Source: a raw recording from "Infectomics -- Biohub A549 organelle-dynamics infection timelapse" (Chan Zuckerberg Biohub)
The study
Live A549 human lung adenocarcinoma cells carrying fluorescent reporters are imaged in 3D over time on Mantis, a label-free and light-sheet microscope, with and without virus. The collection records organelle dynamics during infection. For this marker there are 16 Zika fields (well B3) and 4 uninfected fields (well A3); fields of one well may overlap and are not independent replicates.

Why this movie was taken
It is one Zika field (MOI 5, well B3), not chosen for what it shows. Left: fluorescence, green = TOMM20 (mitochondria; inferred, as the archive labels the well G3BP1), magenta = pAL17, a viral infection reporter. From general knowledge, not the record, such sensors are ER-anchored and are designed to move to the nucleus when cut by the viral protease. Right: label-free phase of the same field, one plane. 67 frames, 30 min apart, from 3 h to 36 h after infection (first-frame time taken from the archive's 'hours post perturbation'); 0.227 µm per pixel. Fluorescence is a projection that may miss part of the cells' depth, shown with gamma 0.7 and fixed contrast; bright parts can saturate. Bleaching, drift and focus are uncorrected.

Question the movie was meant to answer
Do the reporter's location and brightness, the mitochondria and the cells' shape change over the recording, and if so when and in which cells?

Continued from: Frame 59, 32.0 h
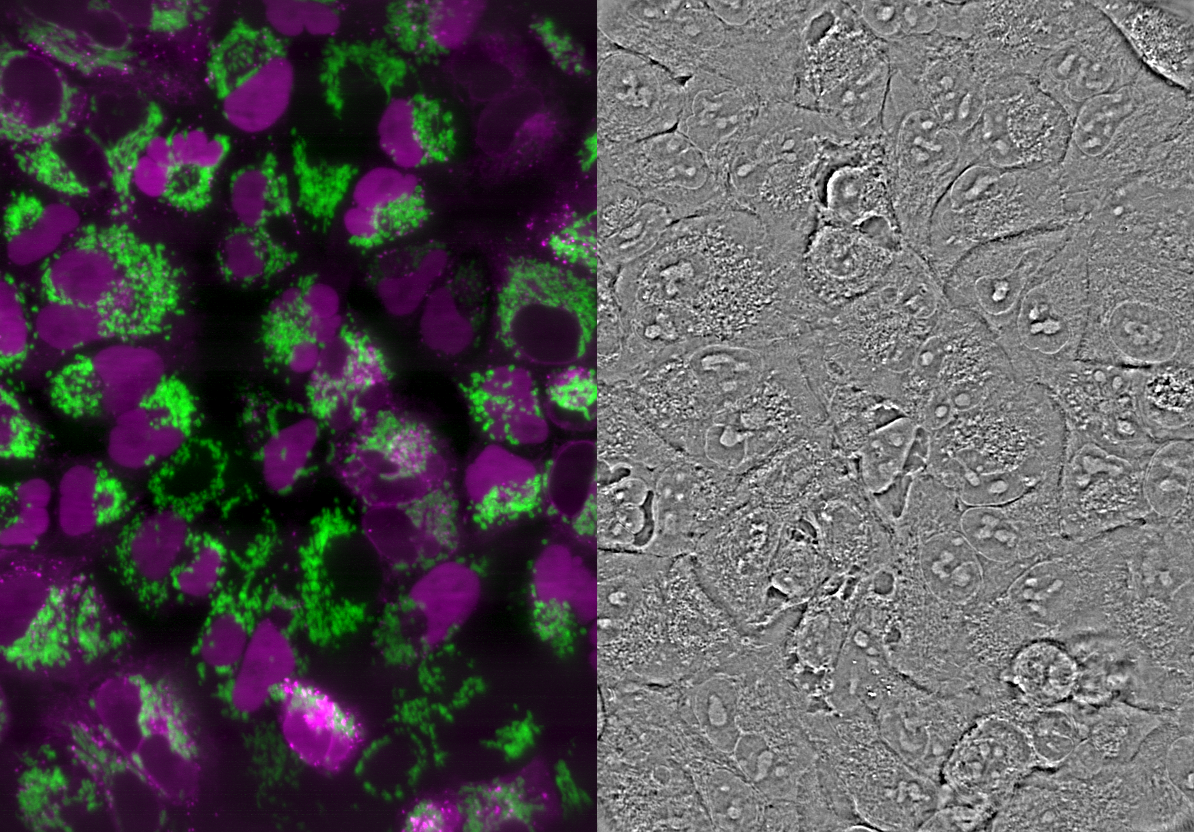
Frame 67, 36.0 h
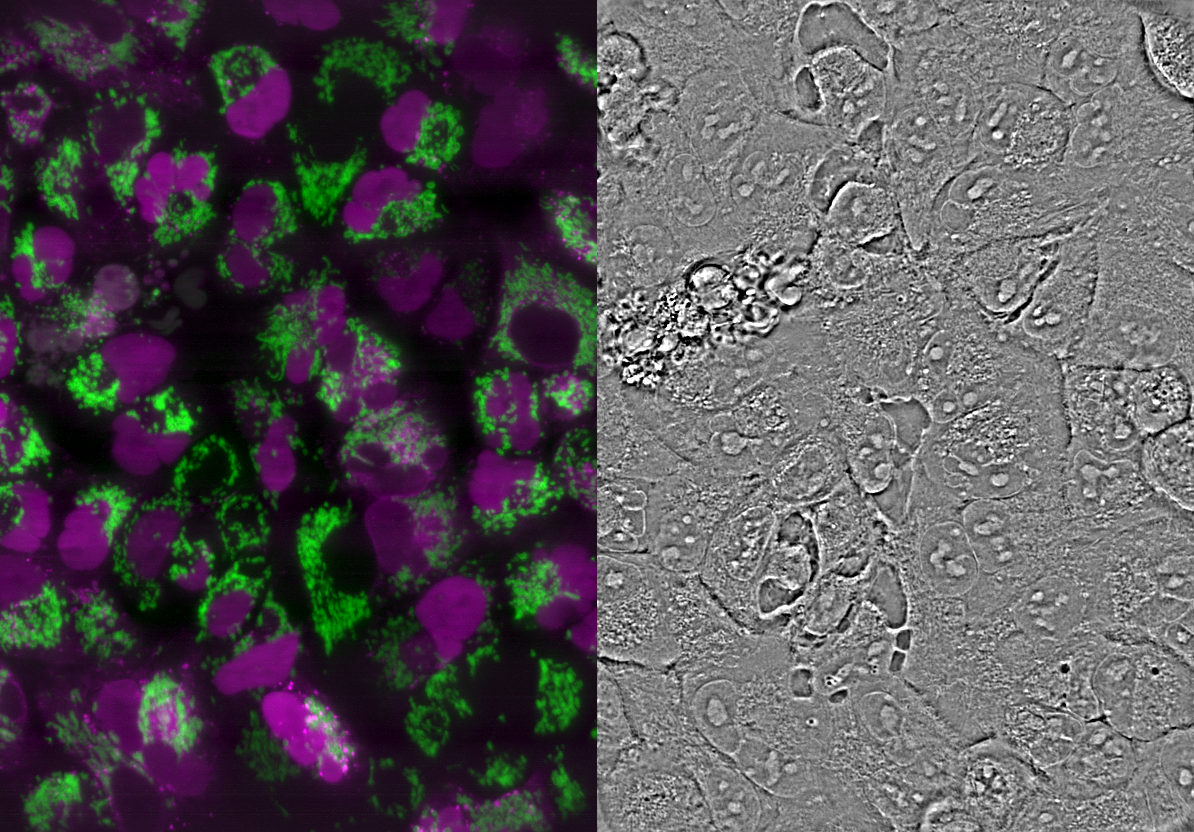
The large left cell or tight pair with two abutting nuclei has died abruptly, the clearest cell death in this recording. It was still spread at 34.5 h, with granular mitochondria around two bounded nuclei. At 35.0 h it was already a shrunken cluster of blebs, and it fragmented further through 36.0 h. Mitochondria lost definition, while TOMM20 and pAL17 became diffuse and dim in rounded bodies, suggesting membrane breakdown and leakage. Apoptosis fits the blebbing, but other lytic deaths could look similar. Its nuclei had filled with pAL17 from about 25 h, three- to fourfold, some 10 h before collapse. Reporter gain thus preceded this death, consistent with advanced infection killing the cell; many equally filled cells survive, so gain alone does not predict it.

A left-edge upper cell rounded by 34.0 h and blebbed heavily by 36.0 h, leaving death or disturbed mitosis possible. In the lower right, the two bodies flattened by 34.5 h, confirming division. Widened clefts in the centre support sustained retraction. Most reporter-expressing nuclei are now smoothly filled with few puncta left, while the right-edge cell keeps a dark nucleus. Protease cleavage is the likeliest cause, but is not directly tested.

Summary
Zika's NS2B-NS3 protease should release the ER-anchored pAL17 reporter so that it enters the nucleus, while TOMM20 follows mitochondria. At 3 h pAL17 sat mainly in rims, puncta and variable nuclear haze. From 13-15 h it began to fill interphase nuclei, first in an upper-left cell, then in several by 17-20 h, and in most reporter-expressing cells by 28-32 h, while puncta faded. Two uninfected fields imaged over the same hours do the opposite: their nuclei keep rims and grow darker inside. The gain therefore goes with infection, and protease cleavage is its likeliest cause, although cleavage is not measured.

The sheet stayed motile and proliferative: cells rounded and divided from 4.5 h to at least 32 h, and spreading neighbours closed the upper gap by 13 h and nearly closed the large one by 15 h. Several cells blebbed and recovered. Many mitochondria became compact beside indented nuclei from about 20 h. Some cells retracted from neighbours from 28.5 h, and a large left cell or tight pair collapsed at 35.0 h.

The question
Mostly answered for the reporter. Smoothly filled nuclear area held near 1-2% of the field until 13.5 h, rose from 15 h and levelled at 7-8% from about 30 h. Another field of the same well rose on a similar course, from 2-4% to 6-9%; two uninfected fields fell from about 4% to 0.3%. Timing is uneven: the upper-left nucleus rose from 13 h, the crescent cell's two daughters from about 19 h, and the abutting left nuclei from about 25 h; a mitochondria-rich cell at the right edge never gained. Overall magenta signal fell, so bleaching works against the gain. Mitochondria compacted without disappearing; their shortening also occurred in uninfected fields, so fragmentation cannot be assigned to infection. Shape changed through division, reversible blebbing, late retraction and one clear death. Limits: one infected and one control well, infection not checked cell by cell, no protease inhibitor, and projection overlap.

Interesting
1. Nuclei became kidney-shaped or lobed around compact mitochondria, clearest in the upper-left cell at 36 h. In other Zika-infected A549 cells, replication vesicles cluster at the MTOC on one side of the nucleus, and mitochondria condense onto such clusters during West Nile infection (PMC13288479). A viral compartment may press on these nuclei. The shape change is clear, the cause uncertain. Staining dsRNA, NS3 and lamin would test it.

2. Mitosis and infection move pAL17 differently. At division the reporter loses its nuclear boundary, clusters on opposite sides of the metaphase plate at 11.5 h, and then refills some daughter nuclei within an hour. The crescent cell's daughters instead kept dark nuclei for about 8 h and then filled slowly. That slow gain resembles a dengue protease reporter, which enters nuclei from 8-12 h after infection (PMC12336820). Uncleavable reporter or a protease inhibitor would separate the two.

3. The left cell or pair that died had gained nuclear pAL17 three- to fourfold over the preceding 10 h. Many equally filled cells survived, so gain may mark a necessary stage rather than a trigger. Its two nuclei came from cells that drew together at 7 h and filled about 2 h apart, which suggests two separate cells. One event gives low confidence. Caspase and membrane-integrity dyes with viral staining, across infected and uninfected fields, would test this.

